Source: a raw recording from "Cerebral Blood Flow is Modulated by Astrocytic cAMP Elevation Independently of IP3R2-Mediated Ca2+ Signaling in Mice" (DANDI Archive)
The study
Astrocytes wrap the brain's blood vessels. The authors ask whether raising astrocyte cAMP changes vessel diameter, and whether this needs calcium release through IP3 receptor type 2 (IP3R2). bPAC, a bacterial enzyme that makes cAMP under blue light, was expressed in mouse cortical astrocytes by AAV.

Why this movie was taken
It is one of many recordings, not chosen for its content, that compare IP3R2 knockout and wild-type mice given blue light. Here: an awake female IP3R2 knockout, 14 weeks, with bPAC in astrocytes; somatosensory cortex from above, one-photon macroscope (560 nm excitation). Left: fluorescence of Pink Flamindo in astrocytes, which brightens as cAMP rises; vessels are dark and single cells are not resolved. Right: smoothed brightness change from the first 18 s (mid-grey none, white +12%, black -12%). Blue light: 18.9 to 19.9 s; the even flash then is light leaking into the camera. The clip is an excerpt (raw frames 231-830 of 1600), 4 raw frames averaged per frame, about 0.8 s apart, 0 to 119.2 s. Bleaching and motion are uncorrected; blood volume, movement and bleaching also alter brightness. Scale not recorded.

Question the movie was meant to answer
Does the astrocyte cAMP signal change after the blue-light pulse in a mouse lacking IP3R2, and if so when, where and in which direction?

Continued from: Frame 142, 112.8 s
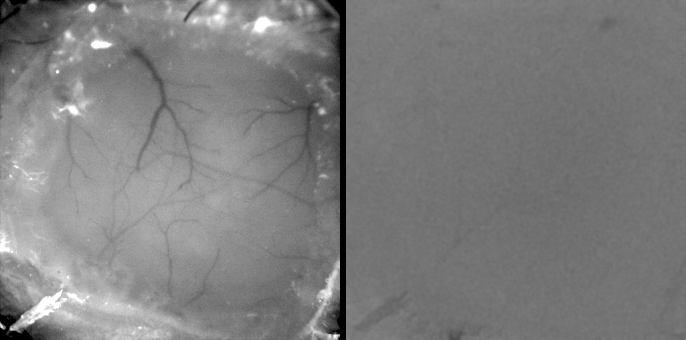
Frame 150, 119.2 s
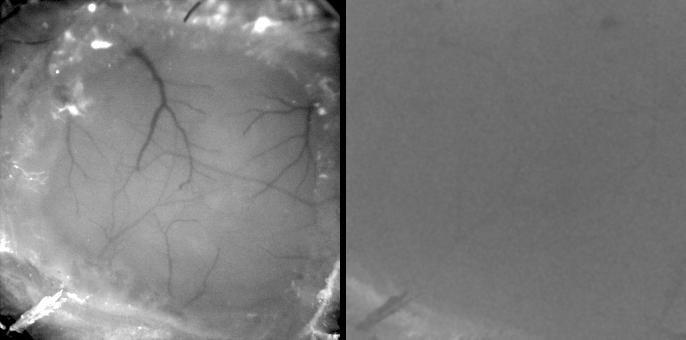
The astrocytes end the excerpt near resting cAMP, about 99 s after the pulse, with neither the central-to-lower patch nor its round focus returning. The cortex lies about 1 to 2% below its pre-pulse level, recovers briefly to about 0.7% below it at 117.6 s as the central tree turns faintly pale, and is lowest, at 1.8% below, now. Extra capillary blood, bleaching and movement could all contribute to that deficit.

The oblique vessel is faintly dark at 115.2 s and the central tree at 116.0 s. Each trace is weak, but the order is the one seen before, so it adds some support for an arteriole filling ahead of the others. The lower margin brightens strongly by 118.4 s while the cortex dims, which points to movement there. No calibre change is resolved.

Over the whole excerpt, the astrocytes' signal rose at the pulse, grew modestly for about 10 s in the central-to-lower cortex, fell to half by about 35 s after the light and was nearly gone by about 72 s after it. That fits bPAC making cAMP without IP3R2. Pink Flamindo alone barely responded to blue light in HeLa cells (PMC5544736), but a bPAC-free control in this cortex is still needed to exclude sensor photoactivation.

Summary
Astrocytes use cAMP made by receptor-driven cyclases and removed by phosphodiesterases. Here, light-activated bPAC should make it directly, without IP3R2. The astrocytes' Pink Flamindo signal stayed near baseline until the pulse at 18.9 s. Leaked light hid the tissue at 19.2 s. At 20.8 s, the first frame nearly free of leak, a broad central-to-lower patch was about 7% above baseline with a small round focus about 1.5 points higher. The patch grew to 8.4% by 29.6 s, and to 9.5% at 35.2 s only during a cortex-wide vessel or movement event. It was 7.4% at 40.0 s, then fell to about 4% by 54 s and 1% by 64 to 66 s, and was barely distinguishable by 92.0 s. A likely sequence is bPAC synthesis first outpacing phosphodiesterases, then shutting off; bPAC's activity in the dark decays with a time constant of about 10 s in oocytes (PMC8522238).

The vessels alternated between pale and dark outlines before and after the pulse. Pale episodes with a brighter cortex came near 8, 35, 48, 70 and 105 s, and most were followed within about 4 s by darkening. Very small sideways brain shifts came just before or with several of them, so movement or arousal probably triggers them. No calibre change beyond about 1 to 2% was resolved. The cortex ended about 1.8% below its pre-pulse level, with bleaching and blood possible contributors.

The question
The movie answers this partly. The astrocyte signal does change in this IP3R2 knockout: it rises within about a second of the pulse, grows modestly for about 10 s, falls to half by about 35 s after the light and is nearly gone by about 72 s after it. The rise is strongest in the central-to-lower cortex and extends toward the lateral tree. Frames at 0.0, 20.8, 56.8 and 92.0 s show rest, rise, partial decline and loss. Growth after the light ended, and persistence through opposite vessel phases, argue against leaked light or blood alone. The signal is probably cAMP, and Pink Flamindo alone barely responded to blue light in HeLa cells (PMC5544736), but without a bPAC-free control here, sensor photoactivation remains possible. A second recording from this mouse gave the same patch and time course. Another knockout and one wild-type mouse also rose at the pulse and returned to baseline within about a minute, but so few animals cannot show whether IP3R2 alters the response's size or timing.

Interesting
1. The round focus behaves differently from the patch. Its excess over the tissue around it reaches full size at once, stays near 1.4 points until about 61 s while that tissue fades, and is half gone only at about 82 s and lost by about 97 s. A plateau then a late fall would suit densely expressing astrocytes whose sensor is saturated; photoactivated material should fade from the start. It reappears at the same place in the second recording. The difference is well supported, its cause is not. Two-photon imaging and a bPAC-free control would separate these.

2. The patch changes shape. Until about 33 s its arm away from the lateral tree is as bright as the side toward that tree; by 60 s the far arm is weaker. Local phosphodiesterase activity, expression or light dose could differ, or cAMP could spread between coupled astrocytes. I am fairly sure of the shift, but spread is a guess. Mapping expression and light dose, then blocking phosphodiesterases or gap junctions, would test it.

3. The oblique vessel leads the central tree. Its darkening and paling run about one frame, 0.8 s, ahead (correlation about 0.66, against 0.24 with no lag). The lead is present before the pulse and in the second recording, so light and cAMP do not cause it. It may be an arteriole, with the central tree downstream. I am fairly confident of the order, but not of vessel type. In other awake mice, large draining veins lose blood as running begins, before the cortex fills (PMC11931294), which could explain the pale phases. Haemoglobin-sensitive imaging with vessel identification and behaviour tracking could test it.

